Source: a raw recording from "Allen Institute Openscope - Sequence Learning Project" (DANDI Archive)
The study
Head-fixed mice on a running wheel passively watch three 2 s greyscale natural movie clips (A, B, C) while a multi-plane two-photon microscope images four visual cortical areas at two depths each. Random-order sessions come before and after training with the fixed sequence A-B-C. The study asks whether cortical neurons come to predict a learned sequence, and whether this is common to several areas.

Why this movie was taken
It is one of many routine recordings, not chosen for what it shows, so it may be uneventful. Awake male mouse 680787 (103 days, Cux2-CreERT2;Camk2a-tTA;Ai93), after three training sessions, 7 min into a random-order session; posteromedial visual cortex (PM), 163 µm deep. GCaMP6f in upper-layer excitatory neurons brightens when a cell fires. Left: fluorescence. Right: dF/F against each pixel's median in this clip, 0% black to 21% white; flickering speckle is noise. Pixels 1.2 µm; 142 frames, about 0.42 s apart, each averaging 4 raw frames; motion-corrected, smoothed. Running speed 0 throughout. Onsets (s): grey -1.2, 4.8, 14.8, 28.8, 54.8; A 6.8, 16.8, 24.8, 30.8, 36.8, 38.8, 46.8, 48.8, 50.8, 58.8; B 0.8, 2.8, 8.8, 10.8, 12.8, 18.8, 26.8, 42.8, 44.8, 52.8, 56.8; C 20.8, 22.8, 32.8, 34.8, 40.8.

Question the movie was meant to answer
Which cells, if any, change fluorescence, when, and is there any consistent relation to particular clips, their order or the grey screen?

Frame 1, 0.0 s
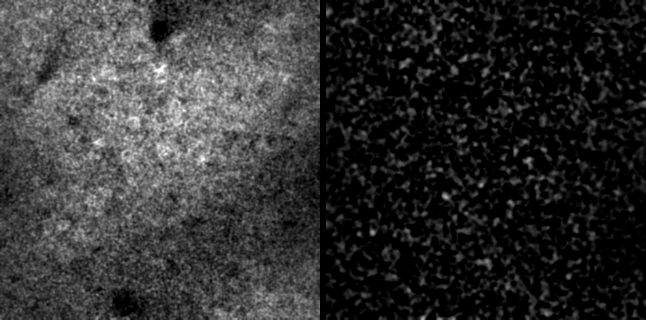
These are layer 2/3 excitatory neurons in PM, a higher visual area driven by primary visual cortex, other visual areas and thalamus. Spikes open voltage-gated calcium channels; the entering calcium binds GCaMP6f, which brightens within a few hundred milliseconds and decays over roughly a second or less. A burst should therefore span a few of these frames, while isolated spikes may be lost in the noise. In other work, upper-layer cells fire sparsely and selectively, so a clip may recruit only a few of them, and inconsistently. With the clips in random order after A-B-C training, cells tied to an image can in principle be separated from cells sensitive to which clip came before.

The network now appears quiet. The mouse is still, and the screen has been grey for 1.2 s, with B due at 0.8 s. Faint rings suggest cell bodies with indicator in the cytoplasm and little in the nucleus, set in diffuse neuropil fluorescence from dendrites and axons; the dark gaps are probably blood vessels, which lack indicator or shade the tissue beneath. The few brighter somata could hold more indicator or more resting calcium, so brightness alone does not show firing. In dF/F, no soma-sized patch stands clearly above the speckle, including in the close-up, so no cell can be called active yet.

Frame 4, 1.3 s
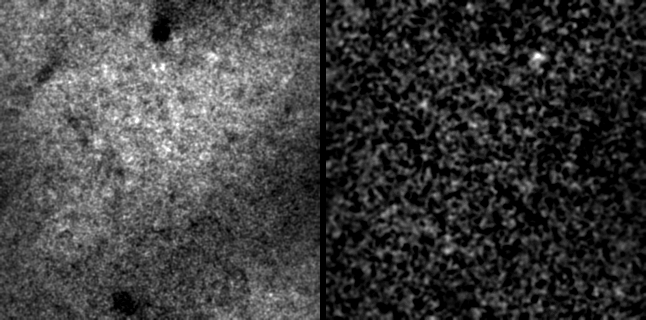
One layer 2/3 neuron has probably just fired a short burst. A soma-sized patch beside the upper vessel stands well above the dF/F speckle at 1.3 s, about half a second after B replaced the grey screen, and a bright spot appears at the same place in the fluorescence. The cell was indistinguishable from background through 0.8 s, so its calcium rose within about one frame, as expected when spikes open voltage-gated calcium channels. Visual drive from B is a plausible cause, but a single coincidence cannot exclude spontaneous firing or a response to the end of grey.

The tissue between somata also brightens faintly and broadly, beginning around 0.8 s and clearer at 1.3 s. This may be calcium in many dendrites and axons as visual input arrives, although a slight focus shift or stray screen light could look similar. Other small spots do not persist and cannot be called active cells. B repeats at 2.8 s, giving the first test.

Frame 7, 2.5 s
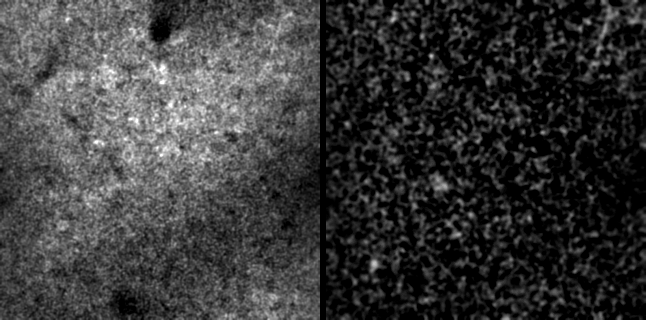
A second layer 2/3 neuron, near the middle of the field, has fired while B is still showing. Its soma brightens sharply at 1.7 s, about 0.9 s into the clip, as a crescent that fits calcium-bound GCaMP6f in cytoplasm beside a dim nucleus. A weaker patch remains there at 2.1 and 2.5 s. The fast rise and slower fade suit a brief burst followed by calcium clearance, perhaps with a few later spikes.

The neuron by the upper vessel is already back in the noise at 1.7 s; a signal lasting one frame makes my burst reading less secure, so it is only a candidate. The diffuse neuropil brightening also subsides by 2.1 s although B continues, which would fit an onset-weighted response or a focus shift.

At 2.5 s a soma-sized patch appears toward the lower vessel, and a thin process, probably a dendrite or axon, stands out near the field's edge. Both need another frame. If image content in B drives the central neuron, it might fire again near 3.7 s.

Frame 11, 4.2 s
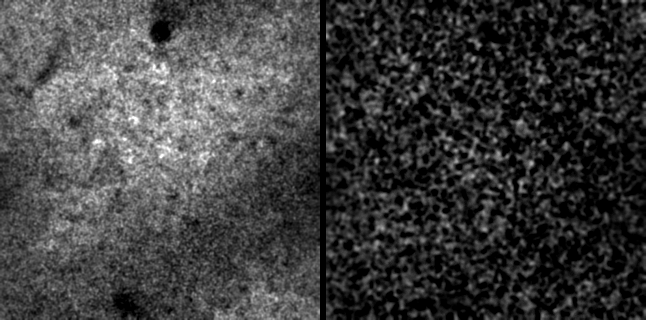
The neuron near the middle of the field may have fired to B again. Its soma shows a modest dF/F patch at 3.8 s, 1.0 s into the repeat and close to the 0.9 s delay seen the first time. That fits drive by a particular image in the clip, but the signal is weak and gone by 4.2 s, so the match is tentative.

A second soma, about 40 µm from the brightly resting cell described next, brightens more strongly than the central neuron at the same moment, 1.0 s into B, for one frame. A different soma, one of those already bright at rest, rises sharply at 3.4 s and fades by 3.8 s. Both are probably brief spike bursts, though neither was seen during the first B. The upper-vessel candidate stays silent on this repeat, and the lower patch and thin process vanish by 2.9 s, so none is confirmed.

Diffuse brightening returns only at 4.2 s, not at B onset, which weakens my onset-response idea. Resting somata brighten in proportion to the neuropil while the vessel lumen stays dark, so stray screen light is unlikely; shared calcium and a change in optical gain remain possible.

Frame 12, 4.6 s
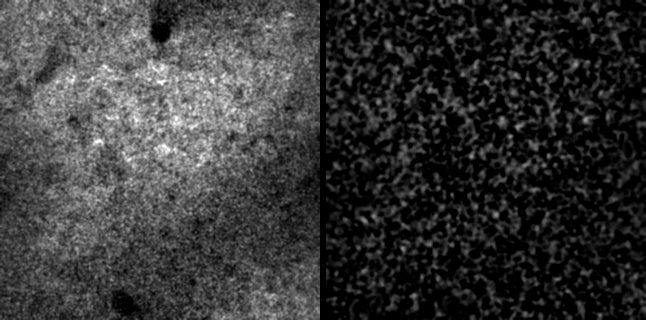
No layer 2/3 neuron shows convincing firing in the last 0.2 s before B gives way to grey: no soma-sized patch rises above the dF/F speckle at 4.6 s, and the small bright spots are no larger than the flicker between frames. The central neuron and the brightly resting one stay in the noise, so their calcium from any earlier bursts has probably been cleared and neither appears to be firing in a sustained way through the clip. Isolated spikes could still go undetected.

The diffuse brightening seen at 4.2 s weakens within one frame while B is still playing. The vessel's dark lumen does not lengthen, and the contrast of resting somata falls in step with the neuropil, so there is no sign that the tissue slid sideways or out of focus. A brief change in shared input to dendrites and axons would fit, but so would a change in blood absorption or illumination that scales all the tissue together. The grey screen at 4.8 s will test for responses to the clip's end.

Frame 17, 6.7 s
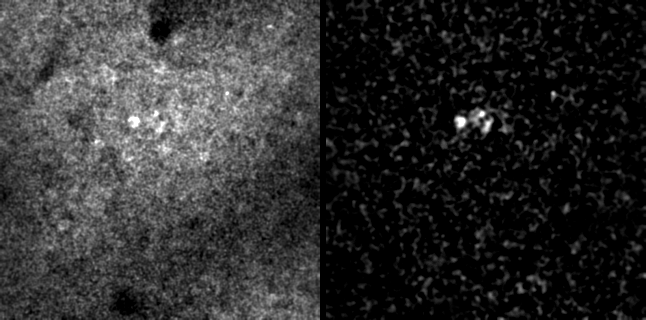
Several layer 2/3 neurons fire during the grey screen, so clip content alone cannot explain activity here. A soma near the field's lower edge brightens at 5.0 s, 0.2 s after B ended, and is almost gone by 5.5 s; it could be an offset response, a late response to B or spontaneous firing.

The clearest cell is a compact soma near the middle, which brightens at 5.9 s, falls into the noise at 6.3 s and brightens more strongly at 6.7 s, probably reflecting two separate bursts. A small bright spot beside the oblique vessel also flashes at 5.9 s, for one frame. Resting somata keep their contrast at 6.3 s, so the central drop is more likely rapid calcium clearance after a short burst than tissue moving out of focus.

At 6.7 s adjacent patches also light up, probably from neighbouring cells or a cell with its dendrites; shared input or local excitation could produce this. A is due at 6.8 s, so this could be spontaneous or anticipatory, or partly a response to A if frame averaging crosses its onset. The first burst, well inside the grey period, has no such ambiguity.

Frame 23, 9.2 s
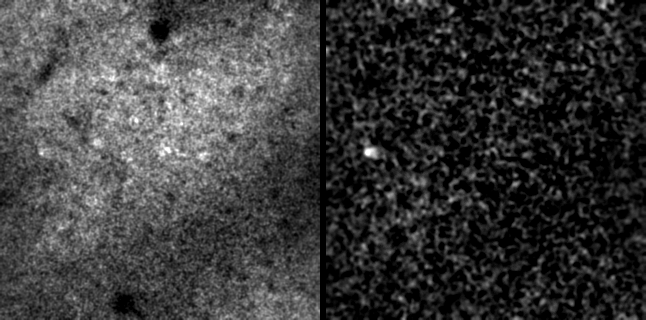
The central cluster falls silent as A begins, making a sustained response to A unlikely for those cells and favouring spontaneous or pre-onset firing. By 7.1 s the compact soma is lost in the noise and only a faint patch remains over its neighbours, as calcium clears.

Three well-separated layer 2/3 neurons then brighten together at 7.6 s, 0.8 s into A: one near the upper margin, one about 100 µm from it toward the same side, and one in the opposite lower corner. A fourth, weaker spot appears with them. Each lasts one frame, but so many in one frame at such distances is unusual here, and suggests common visual drive by an image in A. Chance co-firing cannot be excluded from one presentation.

Another neuron, near the field margin beyond the brightly resting cell, lights up strongly at 9.2 s, 0.4 s after B replaced A. It was silent in the two earlier Bs, so it could be sensitive to the A-to-B order, but one event cannot separate that from chance. Diffuse fluorescence also rises slightly, as after the first B but not the second.

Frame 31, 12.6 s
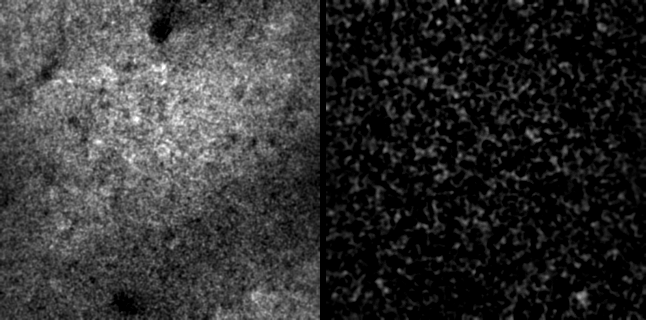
The neuron near the middle of the field fires its strongest burst yet, 1.0 s into B, at 11.8 s, with calcium still clearing at 12.2 s. It brightened 0.9 and 1.0 s into the first two Bs, so three of four presentations have now recruited it at the same moment; only the B that followed A passed without a rise. A second soma about 70 µm away saturates in the same frame, and it too brightened with the central cell at 3.8 s. An image about a second into B probably drives both, with a gain that varies greatly from one presentation to the next.

The neuron near the field margin has a different pattern. Its soma brightens further from 9.2 to 9.7 s and is in the noise by 10.1 s. It does not respond when B repeats from 10.8 s, so A-to-B sensitivity, adaptation and chance all remain open.

Another soma, below and beside the upper vessel, flashes at 10.9 s and is gone by 11.3 s. Only 0.1 s into B, it probably reflects firing late in the preceding clip, or spontaneous firing. Diffuse brightness rises and falls without following the clip. A faint patch near the lower edge at 12.6 s is unconfirmed.

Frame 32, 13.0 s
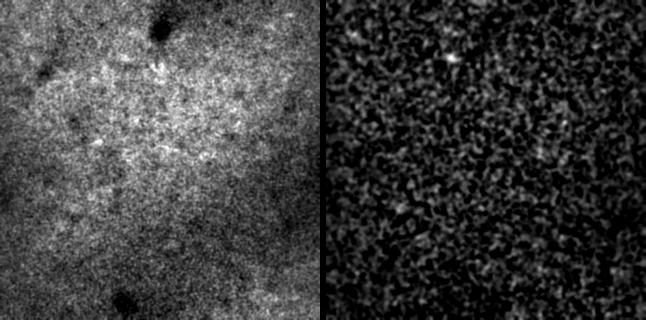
A layer 2/3 neuron near the upper vessel has probably just fired a short burst. Its soma is in the noise at 12.6 s, then rises to a compact, bright dF/F patch at 13.0 s, as fast calcium entry during spiking would produce. This is 0.2 s into the third consecutive B, so it could be an early visual response, but firing at the end of the previous B or spontaneous firing would also fit. It lies on the other side of the vessel from the cell that flashed at 10.9 s, some 80 µm away, so it is a different neuron. That earlier cell is silent at this B-to-B transition, which counts against it responding reliably whenever B follows B.

The lower-edge patch at 12.6 s disappears and stays unconfirmed. The neuropil brightens slightly and broadly, and resting somata brighten with it, while the vessel keeps its outline. That gives no support to tissue moving in depth; shared input or a brief change in blood absorption or illumination could produce it.

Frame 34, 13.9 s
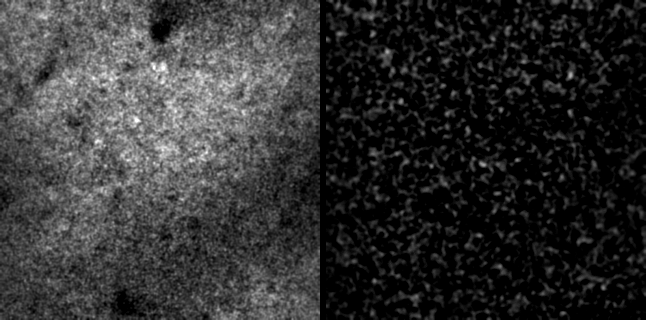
The layer 2/3 neuron that fired just after the B-to-B switch is clearing its calcium. Its soma remains as a smaller, weaker dF/F patch in the same place at 13.4 s and is lost in the noise by 13.9 s. That stepwise fade fits GCaMP6f decay and makes a real burst early in B more secure, though not its cause.

A second soma, deeper into the field from that cell, flashes at 13.4 s, 0.6 s into B, and is gone at 13.9 s. It may have fired briefly, but a single frame leaves it a candidate. A weaker patch near the middle at 13.4 s is some 60 µm from the central B-responding neuron, so it belongs to another cell or to noise. The central neuron itself shows no clear rise at 13.9 s, 1.1 s into the clip, although it fired strongly at that phase of the previous B. Whatever image drives it does so on some presentations only; adaptation after repeated Bs is one possible reason.

The tissue between somata dims broadly by 13.9 s although B continues, so diffuse brightness is not following the clip.

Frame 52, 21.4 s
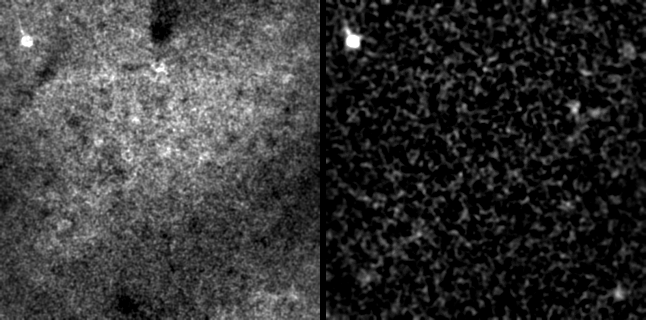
Layer 2/3 neurons fire in turn through late B, grey, A, B and C, and several do so at moments they have used before. The soma below and beside the upper vessel, the cell of 10.9 s, is brightest at 14.7 s, 1.9 s into B, and still bright at 15.1 s. It therefore began before grey, so late images in B explain it better than clip offset, though it was silent as the B before this one ended.

In grey, thin processes near the margin light up at 16.0 s and a separate soma at 16.4 s. The brightly resting neuron bursts 0.4 s into A (17.2 s) and stays bright for about a second. At 17.7 s, 0.9 s into A, two of the cells active at 7.6 s brighten again, a first sign that A recruits the same cells. A soma in the lower corner fires as A ends, at 18.5 to 18.9 s.

In the next B the central neuron brightens at 1.0 s (19.8 s), its fourth rise at this phase. The margin cell does not respond to this A-to-B switch, weakening the order idea. At 21.4 s, 0.6 s into C, a soma beyond the oblique vessel is intensely bright with an attached process, probably a dendrite invaded by back-propagating spikes.

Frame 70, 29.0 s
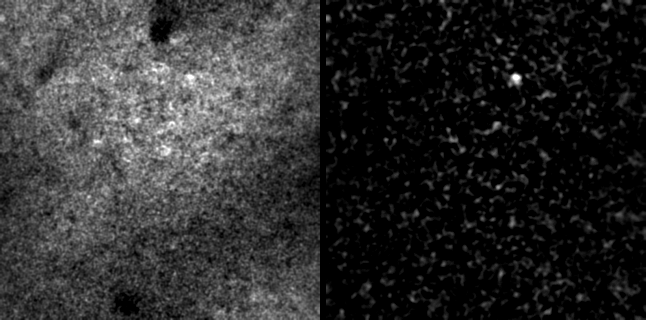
C recruits one neuron twice at the same phase. A soma toward the field margin, faint at 21.4 s, saturates dF/F at 21.9 s, 1.1 s into the first C, and brightens again at 24.0 s, 1.2 s into the repeat. The cell with the bright process does not: it has cleared by 22.7 s and stays dark through the second C.

A now shows a consistent ensemble. At 25.6 s, 0.8 s into the clip, the three separated cells of 7.6 s all brighten together again, the one in the lower corner most strongly, and the weak fourth returns with them. Shared visual drive by an image in A explains this better than chance. At 26.5 s, 1.7 s into A, the other lower-corner soma fires, as it did late in the previous A.

The margin neuron of 9.2 s fires 0.9 s into B at 27.7 s, again after A. With one A-to-B miss between, order sensitivity is possible but unreliable. The neuron below and beside the upper vessel fires at 29.0 s, 0.2 s into grey. It has been seen only around the ends of Bs, with B following once and grey twice, so late B images fit best, although it skips most Bs.

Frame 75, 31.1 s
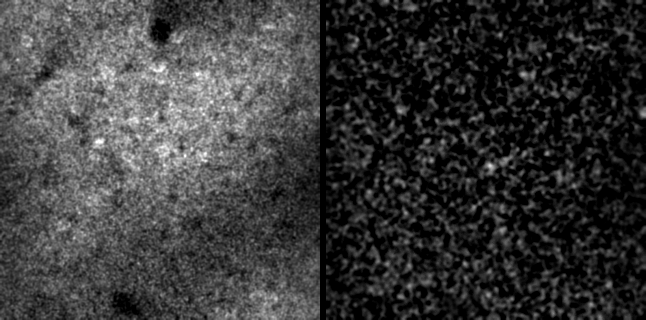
A layer 2/3 neuron in the corner of the field, beyond the oblique vessel, fires a burst during grey, so this firing has no immediate clip content to drive it. It is the cell that was intensely bright with its process 0.6 s into the first C at 21.4 s, and since it stayed dark in the repeated C, C content now looks a poor explanation for it. Its soma brightens at 30.3 s, 1.5 s after B ended, as a ring in fluorescence, fitting calcium-bound GCaMP6f in cytoplasm around a dim nucleus. It weakens at 30.7 s and is almost lost by 31.1 s, a believable calcium decay. A fainter soma near the lower vessel also appears at 30.3 s, for one frame only. The B-end neuron is already in the noise at 29.4 s, so it does not keep firing through grey.

The neuropil is dim at 29.4 and 29.8 s, then brightens from 30.3 s and most at 31.1 s, 0.3 s into A. Visual drive from A may add to this, but cannot explain its start. The upper vessel changes little, so focus shift is not evident here; a change in arousal is one guess. Small spots at 31.1 s remain unconfirmed.

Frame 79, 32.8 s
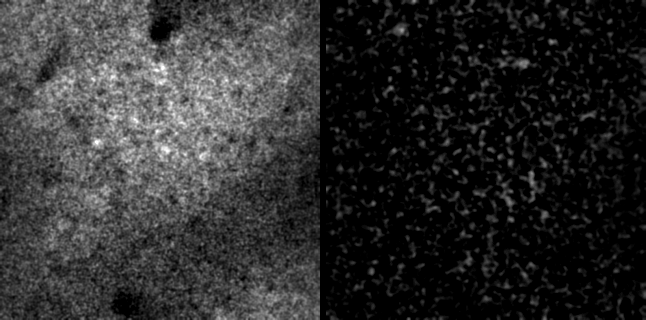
The brightly resting layer 2/3 neuron fires a strong burst during A. Its soma is near its usual level at 31.1 s, saturates the dF/F scale at 31.5 s, 0.7 s into the clip, is smaller but still bright at 31.9 s, and is lost in the noise by 32.4 s. That fast rise and fade over roughly a second fit calcium entry during spiking, then clearance. It also burst 0.4 s into the second A and brightened weakly in the third, after different preceding clips, though it was silent in the first A, which like this one followed grey. An early image in A is therefore a good candidate drive, with a response that varies in size.

The neuron near the upper margin brightens in the same frame, 0.7 s into A. It is in the place that lit up at 7.6 and 25.6 s, 0.8 s into the first and third As, so A has now recruited it three times. Its two usual partners are weak or silent here, so each cell of the group can fail separately. Neuropil fluorescence dims broadly by 32.4 s with A still playing, so it does not follow the clip. C is just starting at 32.8 s, too early to judge.

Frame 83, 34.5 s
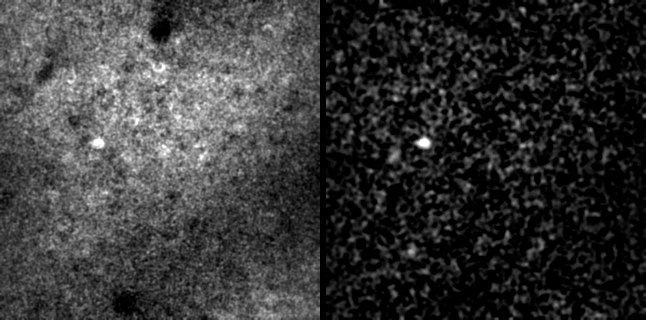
Several layer 2/3 neurons fire in succession during C, each at its own moment. The neuron toward the field margin that fired 1.1 s into the first C and 1.2 s into its repeat brightens at 33.6 s and saturates dF/F at 34.0 s, 1.2 s into this one. Three Cs have now driven it at the same phase, the first two after B and C and this one after A, so image content explains it better than order. Its rise over two frames suggests repeated spikes; it is lost by 34.5 s. A separate soma some 20 µm away flashes earlier, at 33.2 s, with another in the lower corner, both 0.4 s into C.

The brightly resting neuron fires strongly at 34.5 s, 1.7 s into C. That argues against strict selectivity for A; spontaneous firing or features shared by the clips would fit. A neighbour about 40 µm away, which fired with the central neuron during two Bs, brightens at 34.0 s, 1.2 s into C, so its drive is not limited to B. An upper soma at 33.6 s is the first cell seen in this movie, at 1.3 s in B; it too appears under more than one clip.

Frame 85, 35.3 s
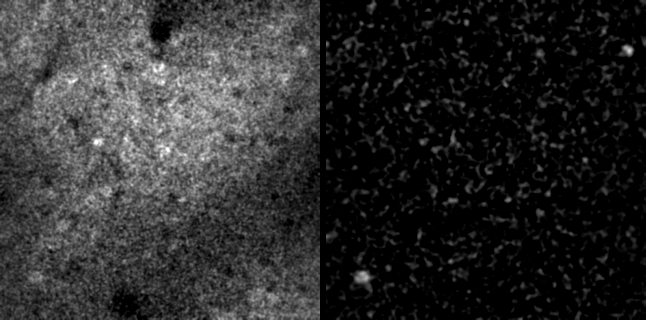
Two layer 2/3 neurons brighten 0.5 s into the repeated C. One lies near the upper margin, the other in the lower corner; both are in the noise at 34.9 s and form soma-sized dF/F patches at 35.3 s. The lower one is the cell that rose 0.4 s into the previous C, so an early image in C may drive it. The upper one is not the soma that flashed then, which lay about 110 µm away, but both 35.3 s positions were faintly raised 0.6 s into the first C. Two weak matches make these candidates for early-C drive, less secure than the neuron that responds 1.2 s into C.

The brightly resting neuron clears its calcium, shrinking to a weak spot at 34.9 s and returning to its resting level by 35.3 s. A soma below and beside it fires at 34.9 s, just as one C gives way to the next. It did the same at 22.7 s, at the end of the first C, so spikes driven late in C are plausible.

Neuropil fluorescence drops broadly at 35.3 s, half a second into the clip, again without a consistent relation to C onset.

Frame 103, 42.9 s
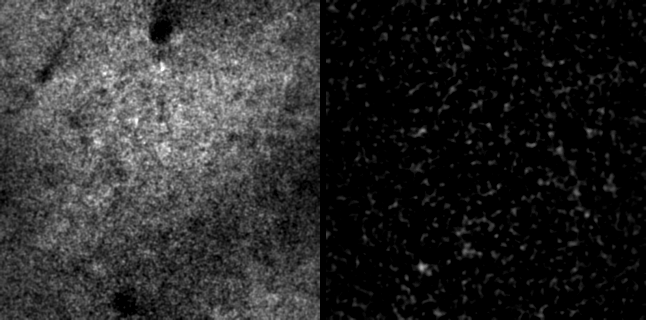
Layer 2/3 neurons continue to fire at fixed moments of their clips, but not on every presentation. The margin neuron that responds 1.2 s into C stays silent in the C that began at 34.8 s, then brightens again at 42.0 s, 1.2 s into the next; four of five Cs have now recruited it. Another soma nearby fires at 41.6 s, 0.8 s into the same C.

The lower-corner neuron that fires as A ends does so again at 38.7 and 40.8 s, 1.9 and 2.0 s after the onsets of two consecutive As. One A followed C and the other followed A; A came next after the first and C after the second. Late images in A therefore drive it better than any particular order. A different soma near the upper margin fires strongly from 37.8 to 38.2 s, 1.0 to 1.4 s into A, and again at 39.9 s, 1.1 s into the repeat, although it was not active in the earlier As.

By contrast the brightly resting neuron is silent in both As, and the group active 0.8 s into earlier As is weak or absent. Variable gain or adaptation may explain this. Brief bursts at 35.7 and 36.1 s come from other cells. A patch near the lower vessel at 42.9 s, 0.1 s into B, is unconfirmed.

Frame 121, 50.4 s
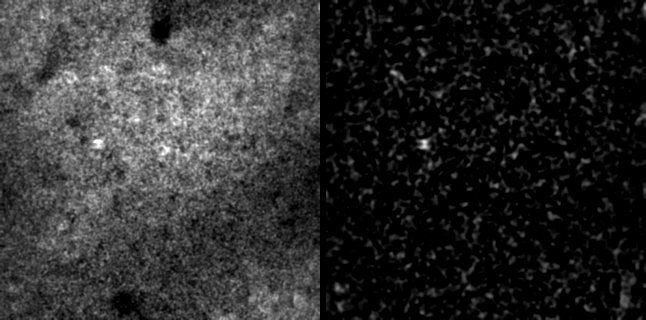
A's responding layer 2/3 neurons return in two consecutive presentations. The brightly resting neuron fires 0.3 s into A (47.1 s) and then much more strongly 0.4 s into the next (49.2 s), saturating the dF/F scale and fading over more than a second. At 47.5 s, 0.7 s into the first of these As, the cells near the upper margin and toward the side margin brighten; at 49.6 s, 0.8 s into the second, both rise again with the lower-corner cell. The first of these As followed B and the second followed A, so image content fits better than order. The late-A neuron is faintly active again as the first A ends.

In the preceding Bs, a soma toward the margin fires strongly at 43.7 s, 0.9 s into B, and another at 44.1 s. A soma at the upper edge brightens 1.8 s into B (44.6 s), as it did at 28.6 s. The neuron below and beside the upper vessel then fires at 45.0 s, 0.2 s after that B ended and the next began. It is silent at the end of that next B. Its bursts at the ends of four Bs, and nowhere else, make late B images a likely drive that succeeds on a minority of presentations.

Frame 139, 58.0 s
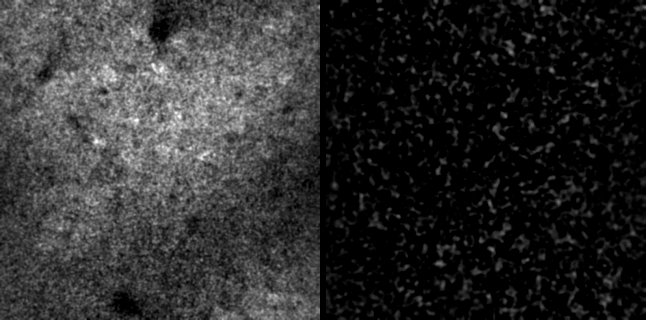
One layer 2/3 neuron beyond the upper vessel fires a strong burst late in A, and the imaged population then becomes sparse. Its compact soma saturates dF/F at 52.5 s, 1.7 s into the clip, and is equally bright at 53.0 s, 0.2 s into B. Because it rose before B, early B images and the A-to-B switch cannot have started it. The late-A neuron in the lower corner is active just after one A ends (50.9 s) and again at 52.5 to 53.0 s, so it has now fired at the ends of seven As.

At 51.7 s, 0.9 s into the third A in a row, the side-margin and upper-margin cells of the A group brighten again, while their lower-corner partner and the brightly resting neuron stay silent. The members are evidently recruited independently, whatever image they share.

At 53.4 s, 0.6 s into B, the cell that fired early in B at 13.0 s brightens. The neuron suspected of A-to-B sensitivity does not, so it has missed two of four such transitions. In grey the vessel-side neuron is silent after this B, and only weak or single-frame patches appear, as in the next B.

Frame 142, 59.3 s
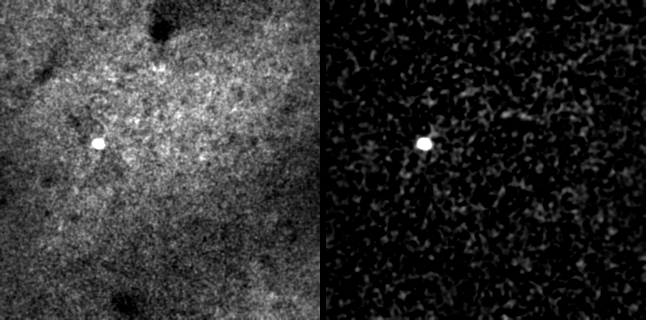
The brightly resting layer 2/3 neuron fires another strong burst early in A. It is near rest at 58.8 s, then its soma saturates dF/F at 59.3 s, 0.5 s into the clip. Clear bursts have now fallen 0.3 to 0.7 s into five of ten As, with a weaker rise in a sixth. They followed grey, A and B, which favours an early image in A over clip order or the grey-to-A transition. It was silent in four As, and brightened at times in B and C, so the response is neither reliable on each presentation nor strictly selective.

Near the margin, a soma with a smaller spot that could be its dendrite or a neighbour fires at 58.4 s, 1.6 s into B, and has mostly cleared by 58.8 s. It lies within about 7 µm of the C-responding neuron, but its elongated shape is different, so it may be a neighbour overlapping that cell. The surrounding neuropil brightens slightly at 59.3 s, possibly from visual input or a change in optical gain.

